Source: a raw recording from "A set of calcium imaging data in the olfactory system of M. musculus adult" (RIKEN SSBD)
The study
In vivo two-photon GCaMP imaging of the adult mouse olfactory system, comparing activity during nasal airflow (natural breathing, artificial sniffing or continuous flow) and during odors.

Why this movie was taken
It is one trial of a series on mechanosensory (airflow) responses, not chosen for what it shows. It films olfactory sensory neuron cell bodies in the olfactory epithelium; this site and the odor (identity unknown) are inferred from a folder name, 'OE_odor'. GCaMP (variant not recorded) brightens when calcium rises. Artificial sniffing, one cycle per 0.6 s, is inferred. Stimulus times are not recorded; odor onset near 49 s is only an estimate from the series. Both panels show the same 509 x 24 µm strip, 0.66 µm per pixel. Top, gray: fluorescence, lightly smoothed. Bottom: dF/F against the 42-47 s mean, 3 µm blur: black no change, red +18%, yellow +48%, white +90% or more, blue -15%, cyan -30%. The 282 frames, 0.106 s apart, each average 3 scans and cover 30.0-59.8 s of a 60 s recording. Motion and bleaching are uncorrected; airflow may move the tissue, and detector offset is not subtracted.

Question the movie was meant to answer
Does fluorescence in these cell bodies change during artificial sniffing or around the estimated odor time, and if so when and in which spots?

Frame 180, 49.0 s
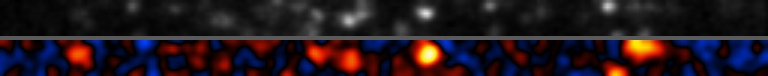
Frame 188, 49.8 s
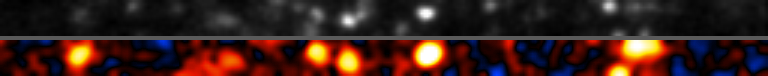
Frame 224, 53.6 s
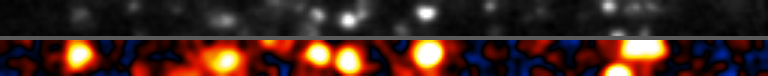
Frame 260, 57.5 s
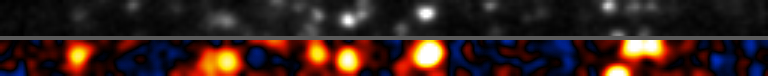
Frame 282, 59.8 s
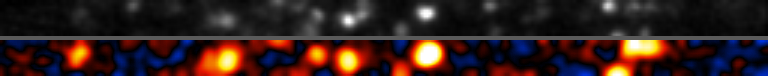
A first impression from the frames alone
Onset and persistence do not follow one sensitivity axis: the earliest and the latest strong responders both stay elevated, while cells with intermediate onset decay. Seen: the leading soma rises from about 48.4 s and is still at the top of the dF/F scale at 59.8 s. The slow soma rises only from about 49.3 s, nears its plateau at 52-54 s and also barely falls. The cluster and end-cell neurons start in between and lose about 30-70% of their rise. Inference: if every cell saw the same rise and fall of odor and differed only in receptor affinity, a late, weakly driven cell should also switch off early. The slow soma breaks this rule. It may have slow transduction or calcium clearance, retain odor locally, respond to another odor component or a metabolite made in the mucus, or be a sum of out-of-focus cells. GCaMP saturation could explain the leader's plateau, but less easily that of the slow, dim soma.

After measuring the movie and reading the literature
A smell-sensing cell that starts late yet persists
When a probable odor reached one mouse's nose, one dim spot out of ten measured lit up last yet was still almost fully bright ten seconds later, in four of four repeats of the same field; the cause is not known.

First, what could not be tested: when the odor valve opened or closed, whether the soma is one cell in depth, and its intrinsic clearance. The cause is therefore inferred. Everything comes from one field, and the claim concerns one of ten responding spots.

If olfactory neurons shared one odor time course and differed only in sensitivity, each cell's brightness would be a monotone function of any other's. A late starter would stop early. One soma breaks this. In four of four trials it reaches half-plateau latest (50.25-50.46 s) yet keeps 91-96% at 59 s, the most of all ten. Removing extrapolated baseline drift leaves 87-95%, still the most. No monotone function of any of the seven intermediate cells reproduces its trace: error 0.142-0.163 against noise near 0.042. By contrast the leader, earliest in four of four trials, is fitted from those same seven to 0.048-0.067. Thus the first reader's leader is not a separate breach of the rule; the slow soma is.

Display clipping exaggerated the leader's plateau. Unclipped, it keeps 82-85%. Averaging and smoothing are common to all cells and too brief to make the lag. The recording stops at 59.8 s, so the slow soma's eventual decay is unseen.

The slow blob is composite. Its left part rises earlier and decays to 0.62. Two-part unmixing keeps the right part slow and persistent, but a three-part split gives one less persistent component in two trials. No sum of the other recorded waveforms fits; overlap with a differently behaving, unseen cell stays possible.

A saturating transform followed by a 1.4-1.6 s filter predicts held-out trials at 0.055-0.074, against 0.186-0.201 for the transform alone. I infer a strongly driven but slow cell, whether from calcium handling, transduction or local odor. But this model is not general: C1 fits it poorly, and filtering the leader alone works too. Odor lasting to 60 s with adaptation in other cells also remains open. That early cells persist longer among the other eight is only a tendency (rho -0.76; without the leader p = 0.12).

The nearest opened paper, PMC7335155, already states that kinetics among somata in one field are highly diverse and stable across trials; PMC9354957 shows varied latencies in 410 somata. What remains is one reproducible cell in which onset and persistence are explicitly dissociated. The likely source paper could not be read, so novelty is modest and provisional.

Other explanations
1. Odor present to 60 s, with intermediate cells adapting and the slow soma not (not testable: no valve record; decline from about 52 s fits offset or adaptation). About 25%, overlapping the best account.
2. Overlapping cells in depth. For: dim, composite blob; mixed rank-3 NMF. Against: no non-negative sum of the other nine recorded waveforms fits (RMSE 0.135; without leader 0.173). That excludes only waveforms recorded here; no z-stack. About 12%.
3. Later odor component, mucus metabolite or local retention: not testable without odor identity. About 10%.
4. Display, averaging or excerpt artefact. Clipping accounts for part of the leader's plateau, not the unclipped slow soma. Three-scan averaging (0.106 s) and the common smoothing are the same for every cell and much shorter than its 0.4-1.1 s lag. The record ends at 59.8 s, so 'persistence' means within about 10 s; full decay is unseen. About 3%.
Sniff modulation does not discriminate: slow soma 2.2-3.3% of plateau, floor 1.4-2.0%.

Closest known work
Nearest: PMC7335155 (passages opened): OSN soma calcium kinetics within one field are highly diverse, and each cell's waveform is remarkably stable across trials (Supplementary Fig. 1, not seen). Same: diversity and reproducibility. Left as new: the direct comparison of onset with persistence and the monotone-function test, for one cell.
PMC9354957 (passages opened): 410 OSN somata, waveform and latency vary, sorted by latency to peak; no onset-decay comparison in the passages read.
PMC6597857 (passages opened): latency, rise time and duration per inhalation in OSN terminals and bulb cells.
PMC6768483 (passages opened): stronger glomerular responses are not necessarily faster; glomeruli, not somata.
PMC8092659 (passages opened): NCKX4 loss prolongs responses with unchanged activation; does not by itself explain a slow rise.
PMC3240484 (abstract only): glomerulus-specific durations, rise times and latencies.

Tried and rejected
- Leader persistence at face value: partly clipping.
- Any monotone static function of an intermediate cell, linear low-pass of a decaying cell, and non-negative sums: all fail for the slow soma.
- A general saturation-plus-filter model for all cells: withdrawn, because C1 does not fit with exponent 1 and fits only moderately with others.
- Slow soma as leader filtered by about 1 s: fits (0.044), not rejected.
- 'Other cells follow one axis' as a firm rule: weakened. Spearman -0.76, p = 0.03 for eight cells; without leader -0.64, p = 0.12; single trials -0.53 to -0.81.
- Sniff modulation as a clearance test: too noisy.
- A check failed on a syntax error and was rerun as a check.

